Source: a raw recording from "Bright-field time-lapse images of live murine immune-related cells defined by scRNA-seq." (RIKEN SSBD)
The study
Single live mouse cells were filmed in bright field (Nikon Ti2-E, 20x objective), then isolated by an automated cell picker and profiled by single-cell RNA sequencing, which gave each cell its type. One set covers three cell lines; the other, which includes this file, covers primary peripheral blood mononuclear cells (CD4+ T, CD8+ T and B cells).

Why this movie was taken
It is one of many recordings pairing a cell's live images with its sequencing-defined type; it was not chosen for any event. It shows one primary CD8+ T cell, with no treatment or stimulus recorded; medium, temperature and substrate are unknown. The image is a single greyscale focal plane with no fluorescent marker; brightness is optical contrast and depends on focus. There are 30 frames, 1 min apart, from 0 to 29 min. The field is a 32 x 32 µm crop, enlarged 4x (0.08 µm per pixel as shown; original 0.32 µm), so enlargement adds no real detail. Contrast is fixed and no frames were averaged or dropped. The crop appears re-centred on the cell in each frame (inferred), so travel across the dish cannot be read.

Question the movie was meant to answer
What do the outline, surface and internal texture of this cell look like over 29 min, and do they change?

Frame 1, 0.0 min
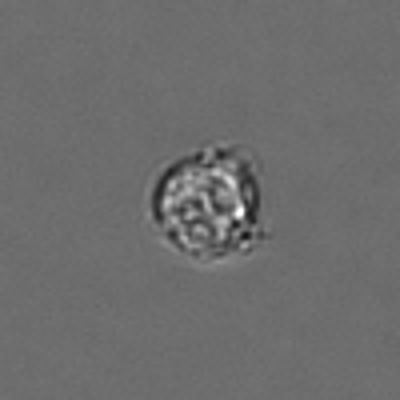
This is a single CD8+ T lymphocyte from mouse blood, identified by its later transcriptome rather than by anything visible here. In a resting cell of this kind, a large nucleus packed with clumped heterochromatin leaves only a thin shell of cytoplasm for the mitochondria, centrosome and a few vesicles. Beneath the membrane, an actomyosin cortex holds the cell round and supports short microvilli. In other work, chemokine or antigen signals break that symmetry, producing a leading edge and uropod or a flattened synapse. Some unactivated blood T cells also polarize and crawl spontaneously in collagen gels, while others stay spherical [PMC2276041]. No stimulus is recorded here, so the movie tests how much the surface and interior change at baseline.

At the start the cell is compact and nearly round, about 9 µm across, with no broad lamellipod or trailing uropod, so it is not overtly polarized for crawling. Its cortex is not uniform: one flank carries a crescent outside the textured body, probably off-centre cytoplasm or a shallow bleb, and small knobs interrupt the edge at two places, one with a short spike. The knobs are over half a micrometre wide, too broad for single microvilli of about 0.1 µm [PMC8006438], so small blebs, folds, bundled microvilli or attached debris are likelier. The coarse interior mottling probably combines chromatin clumps with overlying organelles, though focus also shapes it. One frame cannot establish viability or activation.

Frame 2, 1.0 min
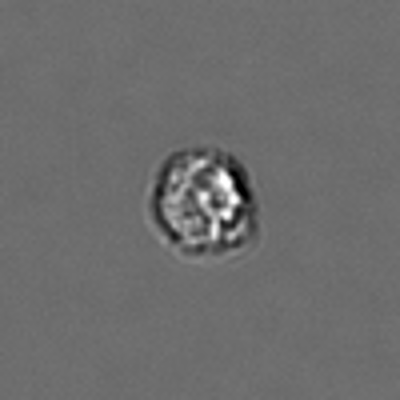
The T cell's surface is labile at baseline: within a minute it loses the paired knobs and the short spike, while staying compact and about the same size. Where the knob and spike stood, a small rounded lobe now sits outside a curved boundary, with a slight notch in the outline beside it. Blebs can turn over this fast: in other cells they expand in 10–30 s and retract over 1–2 min [PMC4632591], and in Arp3-depleted T cells both steps take well under a minute [PMC7028084]. Ruffles may be as quick, so cortical remodelling is a good candidate, but a bleb could also rise and vanish unseen between frames.

The interior looks rearranged too, with strong contrast now concentrated beneath the flank that carried the crescent, which has become a thick, dark rim. Contrast across the whole cell rises by more than a third, so a change in focus or cell height probably accounts for part of this, with the cell or its nucleus turning, or organelles moving, as alternatives. Rolling could also carry the surface features out of view. Whether the crescent was absorbed, or is the same thin cytoplasm seen at a different focus, cannot be settled here. No sustained front–rear axis has formed.

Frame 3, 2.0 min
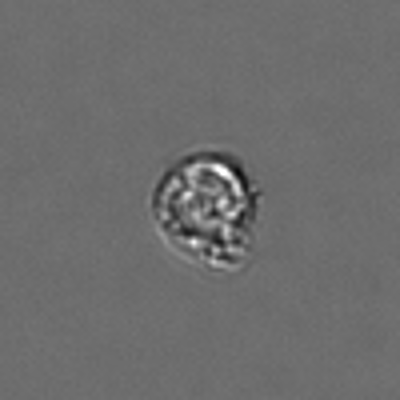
The T cell bulges on one flank. The side that carried the small lobe a minute ago now pushes out as a broader, granular pole, stretching the cell to roughly 9–10 µm along that axis while the opposite side stays smoothly rounded. The asymmetry is mild, with the cell only about a tenth longer than wide. Because the bulge grew where the lobe already stood, a locally extending or weakened cortex is more likely than an unrelated new bleb, though rolling could also bring a pre-existing pole into profile.

The rounded body probably holds the nucleus, and the pole's coarse texture suggests cytoplasm with mitochondria and vesicles gathered beside it; a freshly inflated bleb would usually look clearer. In crawling T cells, organelles gather behind the nucleus in the uropod, but the re-centred crop hides travel, so this pole cannot be called front or rear. A fine spike has also appeared on the adjacent flank, perhaps a microvillus, a retraction fibre or attached debris. Whether the asymmetry lasts is still open.

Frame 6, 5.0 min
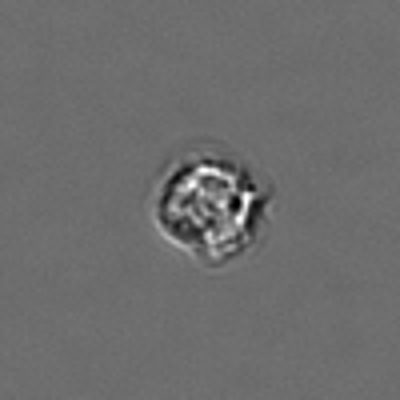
The T cell does not hold the bulge of 2 min. The granular pole was gone by 3 min, shallow lobes then rose on the opposite side, and at 4 min the edge was ruffled and knobbed at several sites. By 5 min the cell is compact again, with a smaller granular bulge near the old pole and a pointed projection on the adjacent flank, near where the spike stood. The 2 min pole was thus a passing deformation, not established polarity.

Protrusions that come and go within about a minute suggest local actin assembly and actomyosin contraction competing around the cortex, with no site winning. In migrating T cells, a dominant front usually suppresses its rivals. Rolling could bring fixed bumps in and out of profile, but would not easily explain both the multi-site roughening and its subsidence.

The dark, roughly 1 µm spot beneath the projection may be a vesicle or lipid droplet, though similar spots lined the opposite rim at 3 min and focus affects them.

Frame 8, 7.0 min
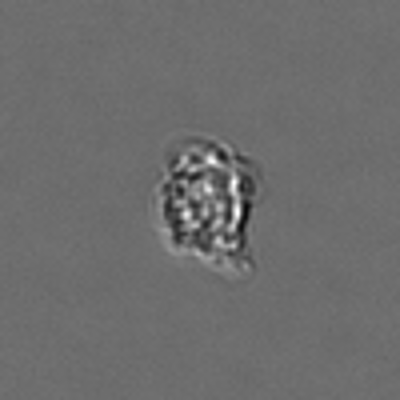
The T cell first rounds up, then within a minute makes its largest deformation so far. At 6 min the granular bulge is gone, the pointed projection is reduced to a faint nub, and the body is compact. By 7 min it is about 11 µm long with a body only 7–8 µm wide. Its projected area grows by about 14%, close to what a rounded body gains when drawn out at constant volume, so lengthening with narrowing suggests redistributed volume rather than swelling.

A thin, pale shelf now extends from the end near the old granular pole, tipped by a small knob. Its low contrast suggests little organelle content, more like an actin-rich lamella or ruffle than that earlier pole, although a tether pulled from the membrane is possible. A faint rim on the adjacent flank at 6 min may be its precursor. The opposite end carries a granular cap, and a smaller lobe rises beside it, so protrusion is still not confined to one site. Rolling could expose a long axis, but probably not create the shelf.

The dark spot seen at 5 min cannot be followed, so it is not a reliable landmark.

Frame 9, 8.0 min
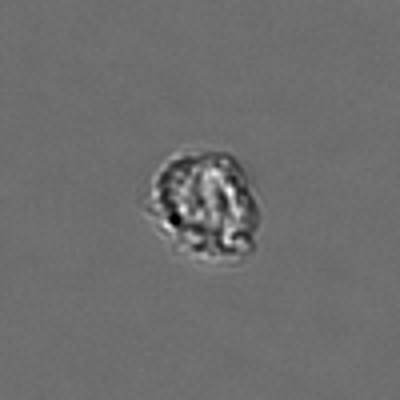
The T cell pulls back the 7 min elongation within a minute, returning to a compact body about 9 by 9–10 µm. The far granular cap and its neighbouring lobe have merged into a smooth contour, while the shelf has shortened to a thin pale margin. Near its former tip sits a rounded lobe of about 1.5 µm, possibly the shelf folding back as a ruffle or a small bleb. Shortening with widening fits cortical actomyosin tension rounding up the cell, though rolling could contribute by turning the long axis out of view.

The interior now shows elongated streaks where it was granular. These could be a creased nucleus or surface folds lying over it, and a focus shift could favour either.

A sharp dark spot about 1 µm wide lies beneath a small point on one flank, much like the 5 min pairing but on the opposite side of the cell. The same vesicle or droplet would have had to cross the cell or turn with it in three minutes, so a different structure is likelier; it lies nearer to where one of the 3 min spots stood. The largest deformation so far was therefore also short-lived, without establishing a lasting axis.

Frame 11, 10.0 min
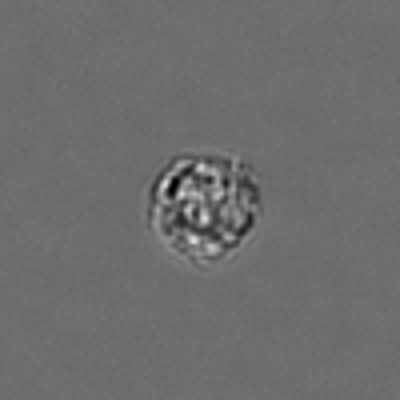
The T cell makes another short-lived protrusion, then rounds up again. At 9 min a cap about 1.5 µm deep bulges from one flank outside a sharp, smooth arc, while a small knob and a low lobe sit elsewhere on the edge. The smooth cap could be a bleb, with membrane lifted from the cortex, or cytoplasm displaced beside the nucleus, in which case the arc may be the nuclear margin. By 10 min the outline is nearly circular, about 8.7 µm across, with only a faint bump at one end. Cortical tension drawing the cap back in is likely, though rolling could turn it out of profile.

The elongated interior streaks seen at 8 min have given way to coarse mottling, favouring transient surface folds or a changed view over a lasting nuclear crease. The round dark spot is absent at 9 min; an elongated dark patch appears under a different part of the rim at 10 min, so a single persistent droplet now looks less likely.

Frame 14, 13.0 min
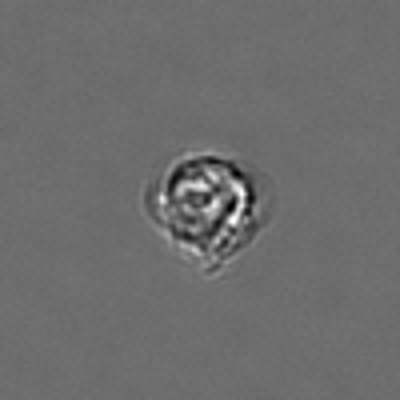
The T cell leaves its rounded state and, by 13 min, separates into a compact body and thin peripheral extensions. At 11 min the edge roughens, with small projections on opposite flanks and a granular lobe between them. By 12 min the body is oval, with a pointed fold at one end and a fine spike on the opposite flank. At 13 min a sharply bounded, round body about 7 µm wide is flanked by pale margins, with a granular wedge narrowing to a tip.

The body probably contains the nucleus, while the wedge is probably cytoplasm and organelles pushed aside; the pale margins fit thin ruffles or lamellae. The tip lies at a different place from the 12 min fold, so the fold shifted, the cell turned, or a new protrusion formed. Sustained polarity is still not shown.

A dark spot stays near one flank from 10 to 12 min, making a short-lived association with one vesicle or droplet more plausible than I last suggested, although it is not distinguishable at 13 min.

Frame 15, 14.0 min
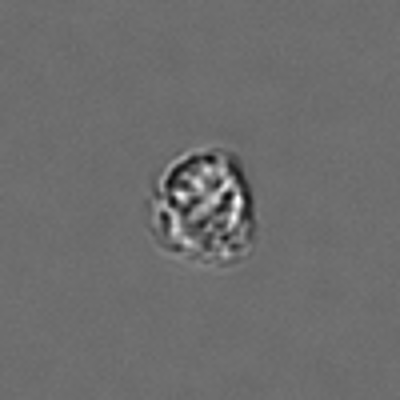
The T cell draws in its pointed tip and pale side margins, and its peripheral cytoplasm gathers into a broad, granular base. The width including margins falls from about 10 to 8–9 µm while the length shortens only slightly, to about 9.5 µm, so thin extensions are being lost rather than the whole cell rounding up. Actomyosin contraction with actin disassembly in the ruffles would probably do this within a minute.

The granular material stays on the side that carried the wedge, and a curved band along the adjacent flank keeps its place, arguing against a large roll. On the opposite flank, a notch now sets off a lobe where a pale margin lay, perhaps that margin folding back or cytoplasm filling it. The elongated dark patch inside could be a vesicle or a gap beneath the fold.

The sharp border of the round body has broken up into crossing streaks, so my reading of it as a nuclear outline is less secure; surface folds or a focus shift could cause this.

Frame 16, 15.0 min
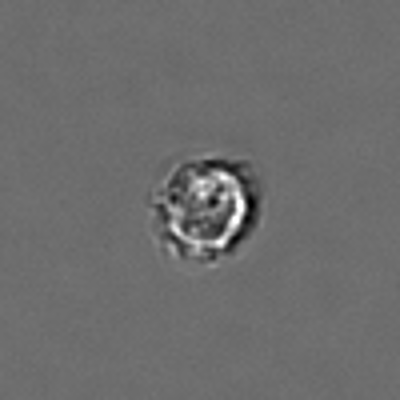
The T cell rounds up again, ending the broad-based shape of 14 min. The cell shortens from nearly 10 to about 9 µm while widening slightly, and the granular base shrinks to a few small knobs outside a smooth arc. Cortical actomyosin tension probably pulls this cytoplasm back around the body. The notched lobe on the adjacent flank is also gone, leaving a short spike near the notch, perhaps a residual fold or retraction fibre. A small point has appeared on the opposite shoulder, so the surface is not quiet.

A sharply bounded body, 6.5–7 µm wide, reappears much as at 13 min, and the crossing streaks are replaced by finer mottling. This favours short-lived surface folds over a lasting nuclear crease. The border could be the nuclear margin or the edge of a rounded body above a thin skirt, and a focus shift could strengthen it. Two dark spots under 1 µm wide, one central and one beneath the spike, may be vesicles or droplets, but neither can be matched securely to earlier ones.

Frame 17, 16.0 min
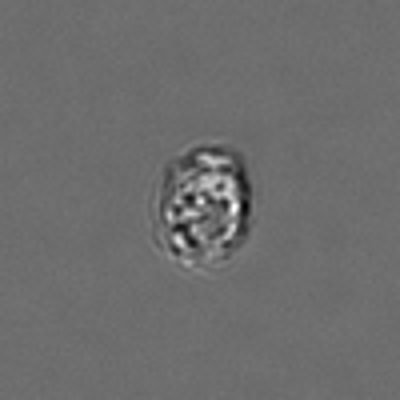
The T cell elongates again, from a nearly round 8.5–9 µm outline to an oval about 10 µm long and 7–7.5 µm wide. Because it narrows as it lengthens while keeping a similar projected area, its volume is probably being redistributed by uneven cortical tension rather than increased. A cap about 1.5 µm deep now rises at the end opposite the granular base. Its bar-like internal texture suggests folded membrane or displaced cytoplasm more than a clear, freshly inflated bleb. The side spike and shoulder point are gone, and the knobs at the base have blended into a rounded, textured end.

The border of the inner body persists along one flank but breaks up elsewhere, while the interior turns coarsely mottled with several dark spots. Its retention on one side argues against a complete roll, though tilt or refocusing could contribute. This border has now faded twice as the cell deformed, so I would not treat it as a reliable nuclear margin.

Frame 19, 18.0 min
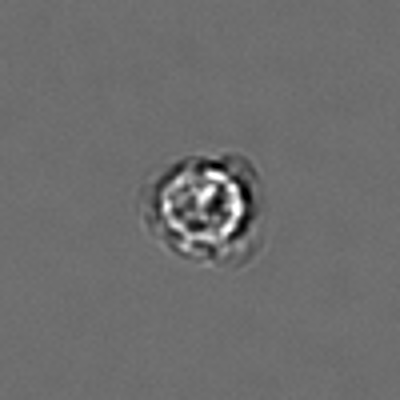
The T cell carries its elongation one step further, then rounds up within a minute. At 17 min it is lopsided and about 10.5 µm long. One flank is smooth, while the granular base has spread and frayed into fine points, probably small ruffles, microvilli or retraction fibres. This suggests that cortical tension and actin assembly differ around the cell. By 18 min the body is a disc 7–8 µm across, and the cap and frayed points are gone. Rounding is incomplete, though: a pale lobe rises on one shoulder, and thin margins and a textured crescent remain around the base and side. These are probably ruffles or shallow blebs that contraction has not drawn in, or that have newly formed.

The sharp inner border now encloses almost the whole body, as it did near 13 and 15 min. Rounding alone does not produce it, because the outline was as round at 10 min without such a border. Contrast across the cell is also the strongest so far, so the body's height relative to the focal plane probably matters; a domed body above a thin skirt or a relaxing nucleus could both give this edge. The elongated axis has again failed to last.

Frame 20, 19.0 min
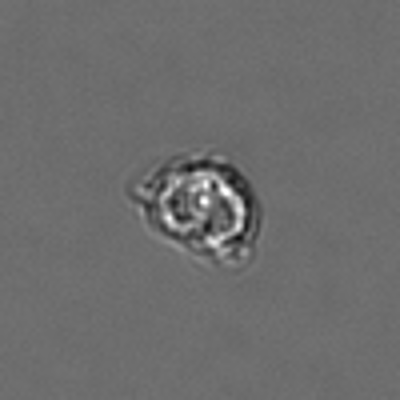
The T cell redistributes its skirt of cytoplasm into two opposed protrusions, ending the partial rounding of 18 min. A pointed projection about 1.5–2 µm long now extends from one flank, and a compact granular lobe sits at the far side of the base, giving a span of nearly 12 µm. The textured crescent that lay along the base has gone, leaving an almost straight edge between the two protrusions. Such an edge suggests membrane or cortex pulled taut between them, perhaps with weak attachment to the dish, though adhesion cannot be seen here. The pale shoulder lobe has flattened into a smooth margin, probably drawn in by contraction.

The inner body keeps its 6.5–7 µm width, but its border is indented and broken toward the base. Its persistence during elongation is further evidence that it does not depend on rounding; it may be a deformable nucleus or a dome edge. The bright central spot with faint rings is probably a small refractile granule or a focus effect. Two competing protrusions still do not establish a front and rear.

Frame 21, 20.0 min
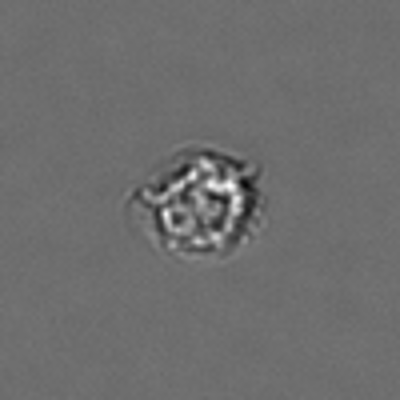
The T cell gives up one of its two opposed protrusions and creases its surface instead. The granular lobe at the base is gone, and the straight edge that ran to it has become rounded. Their loss together fits membrane held taut between two protrusions and then relaxing, though a turn of the cell could also produce it. The pointed projection on the other flank remains near its old place and now continues into a narrow ridge across the body, probably a membrane fold or ruffle. A new hooked point about 1 µm long stands on the opposite shoulder, with fine specks along the margin below it, so activity has shifted around the edge rather than stopped.

The inner border is now angular and broken, and a small ring with a dark centre lies inside it. Overlying folds, or a nucleus deformed by the contracting cortex, could cause this. The bright central spot has vanished, making a focus effect or a moving granule likelier than a fixed landmark.

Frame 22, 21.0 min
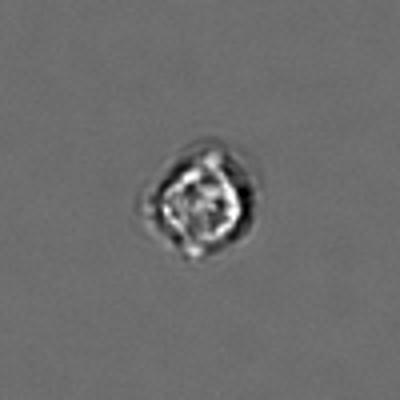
The T cell pulls itself compact again, and its surface creases smooth out within the same minute. The pointed projection, the ridge running from it and the hooked shoulder point are gone, and the widest span falls from about 10.5 to 8.5 µm while the length stays near 9 µm. Their joint loss fits a cortex-wide rise in actomyosin tension flattening folds, though a turn of the cell could hide some of them. A faint knob near the old projection may be its remnant.

Two rounded knobs, each about 1 µm, now sit at opposite ends of the inner body, which tapers toward them. They could be small blebs pushed out as the cortex tightens, or folds seen end-on.

The inner border is again nearly continuous and about 6–6.5 µm wide, and the small ring has vanished. Its angular break-up at 20 min was therefore reversible, favouring overlying folds or elastic deformation over lasting nuclear change; refocusing could also sharpen it.

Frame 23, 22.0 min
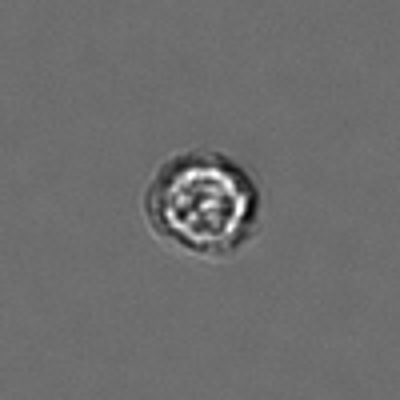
The T cell rounds up more fully, taking in both knobs within a minute while its cytoplasm settles into a thin rim around the body. The outline is now about 9 µm across in both directions, close to its earlier size, so nothing suggests a loss of volume; how much membrane was folded away cannot be seen. Small blebs refilled with cortex and drawn back by myosin could vanish this fast, as could folds pulled flat, though a slight turn could hide either.

The inner body loses its tapered ends and becomes a nearly closed ring about 6–6.5 µm wide. Taper and knobs disappearing together suggests that the same cortical forces shaped both, but this still fits either an elastic nucleus or the edge of a dome.

The rim remains uneven: a pale margin about 1 µm wide has filled out along the flank of the old projection, and faint specks mark the edge near the base, probably low ruffles. Coarser mottling inside could be chromatin and organelles brought into focus, so it is not evidence of chromatin change.

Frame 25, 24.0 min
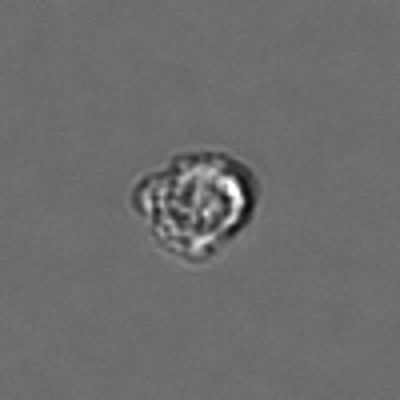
The T cell leaves its rounded state again, first putting out thin margins and then gathering granular cytoplasm on one side. At 23 min faint, pale fringes stand on one shoulder and on the flank that carried the pale margin, while the inner body is drawn to a blunt point between them. These fringes are probably low ruffles or shallow blebs. By 24 min the shoulder fringe is gone, and that flank carries a rounded lobe about 1.5 µm deep, set off by a notch and backed by coarse texture. The cell now spans about 10 µm. Local actin growth or cytoplasm pushed through a weaker cortex could build the lobe, and its texture suggests organelles or folds behind it.

The inner border stays sharp on the opposite flank but breaks up beneath the granular side. One-sided loss favours overlying cytoplasm and folds over a general nuclear change, although tilt or a focus shift could contribute. A small knob at the base and a roughened far margin show that the lobe is not the only active site, so polarity remains unproven.

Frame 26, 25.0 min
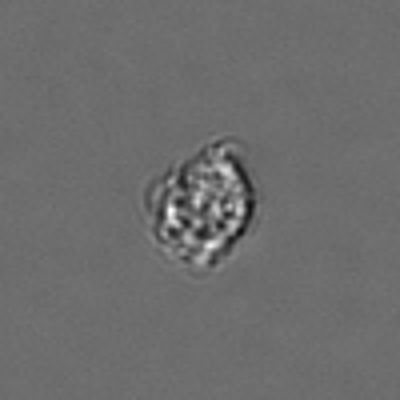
The T cell withdraws most of its granular lobe and lengthens at a steep angle to it, so its long axis shifts within a minute. Only a thin, pale crescent remains where the lobe stood, outside a new, sharper body edge. That fits cytoplasm being squeezed back out of the lobe, leaving a low ruffle or collapsing membrane. Meanwhile the body narrows to about 7.5 µm and reaches about 10.5 µm in length, with a small, pale-rimmed cap, probably a bleb or curled ruffle, at one end and the granular base at the other. Uneven cortical tension could redistribute volume this way. The far flank keeps its smooth, dark rim, which argues against a complete roll, though tilt could contribute.

The inner border is now broken on that far flank too, so its one-sided loss at 24 min no longer singles out overlying cytoplasm. Several dark spots under 1 µm gather in the basal half; they could be vesicles, gaps between folds or chromatin clumps, and a focus shift may have revealed them.

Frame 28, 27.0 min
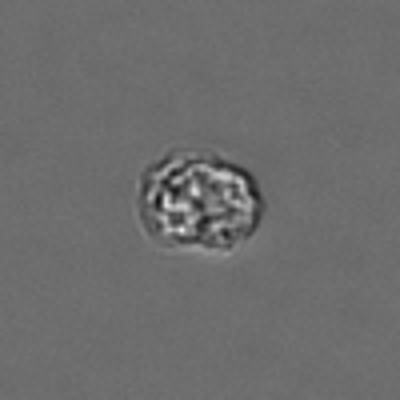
The T cell swings its long axis round in two steps, ending roughly 70–80° from its 25 min direction. By 26 min the end cap and the pale side crescent have been drawn in, leaving a stout oval about 10 by 8 µm whose long axis lies between the old and the new. At its base, a small knobbed lobe and smoother, paler bulges appear, the latter fitting shallow blebs better than the earlier granular cytoplasm. By 27 min these no longer project, the base is flat and slightly indented, and the cell spans just over 10 µm along the new axis and about 8 µm across it. Cortical tension probably flattened the base and pushed cytoplasm sideways.

A stepwise swing is what an in-plane turn of the whole cell would give, but the dark far rim stays largely in place and the texture does not rotate with the axis. Reshaping, with new bulges displacing the axis, is therefore more likely than rigid turning, though tumbling could contribute. Thin pale margins at one end and one shoulder are probably low ruffles. The basal dark spots of 25 min cannot be matched across the change, so they are not dependable organelle landmarks.

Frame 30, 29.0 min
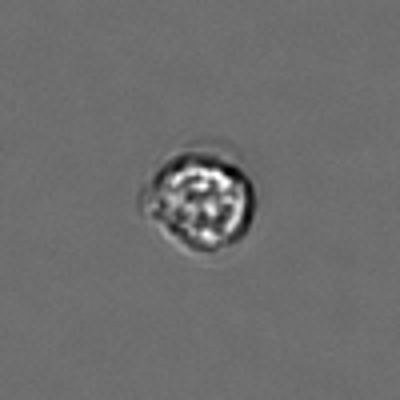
The T cell rounds up once more, giving up its 27 min axis and drawing most of its margin into a compact body. By 28 min the span falls from about 10 to 9 µm, the flattened base bulges out again, and small beads with one tiny knob roughen the end and shoulder that carried pale margins. These are probably ruffles or membrane folds collapsing as cortical tension rises. By 29 min the body is just over 8 µm across, with a granular knob about 1 µm wide left at that end beside a straightened edge.

A thick, dark rim now follows most of the outline. A taller, more spherical cell could produce it, but the equally round cell of 10 min had no such rim, so refocusing is at least as likely, and the rim does not settle what made the earlier sharp borders.

Over 29 min this cell repeatedly deforms and recovers, showing a dynamic cortex but no lasting polarity, sustained spreading or division. The rim is darkest along the same flank in all but two frames, which argues against free tumbling unless uneven lighting produces it. The texture is largely remade from one minute to the next, whether or not the outline changes much, so it gives no secure evidence of nuclear change.

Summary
A T cell's outline reflects cortical actomyosin tension working against local actin assembly and membrane detachment. Here the balance shifts repeatedly without settling. The CD8+ T cell starts nearly round at 0 min, about 9 µm across, with a crescent and small knobs that look different within a minute. A granular pole at 2 min is gone by 3 min. At 7 min the cell lengthens to about 11 µm and puts out a thin shelf, then becomes compact again by 8 min. Similar cycles follow: it elongates at 16–17 min and partly rounds at 18, extends two opposed protrusions at 19 and is compact by 21–22, then lengthens at 25 min and swings its long axis by some 70–80° by 27, through an oval of intermediate direction. It ends at 29 min compact, with one small knob. Narrowing during lengthening suggests redistributed volume. Contraction probably restores the rounder shape. Tilt and focus contribute to an unknown extent, but free rolling is unlikely, because the rim stays darkest along one flank almost throughout. Neither myosin nor actin was visualized, and frames a minute apart can miss whole blebs, which in Arp3-depleted T cells expand in about 19 s and retract in about 32 s [PMC7028084].

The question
The movie answers this partly. The outline clearly changes: it is nearly round at 0, 10, 22 and 29 min, elongated at 7, 16–17, 25 and 27, and drawn into two opposed protrusions at 19. The surface also changes, with short-lived knobs, lobes, pale margins and spikes, as at 0, 8, 21 and 29 min. Internal texture varies from mottling (0 and 29) to streaks (8), scattered dark spots (16) and a sharply bordered body (21). It is largely remade each minute, even when the outline changes little; another CD8+ T cell in the dataset keeps changing inside while smoothly round. Texture change therefore does not report this cell's deformation, and the movie cannot separate organelle or chromatin movement from surface folds, turning or refocusing. No lasting polarity, sustained spreading or division appears. Travel is unreadable.

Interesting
1. The cell elongates repeatedly, but each axis is lost within minutes. A CD4+ T cell on the same plate instead keeps a tapered, often knob-ended tail for most of its recording, so these conditions allow polarity, and this cell's own state may matter. In collagen, too, only 20–50% of unactivated CD4+ T cells migrate spontaneously [PMC2276041]. I am confident of the shape changes, less so of the cause. Live actin and myosin reporters, with chemokine, ICAM-1 or ROCK inhibition, would test this.

2. A sharply bordered inner body, about 6–7 µm wide, recurs at 13, 15, 18–19 and 21–23 min. It is missing at 10 min although the outline is round, so rounding alone does not produce it. It could be a deformable nucleus or the refracting edge of a domed cell at some focal heights. I am confident that it recurs, but not of its identity. A live DNA dye, a membrane dye and rapid z-stacks would distinguish them.

3. The rim is darkest along one flank in all but two frames, while late projections (19, 20, 24 and 29 min) often rise on the opposite side. This could reflect a weak cortical asymmetry or local attachment. Another CD8+ T cell on the plate is most often darkest on a different side, so lighting alone is unlikely, although both cells share one pale edge. Confidence is low. Labelled ezrin or CD44 with interference reflection imaging, in many uncropped cells, would test both.

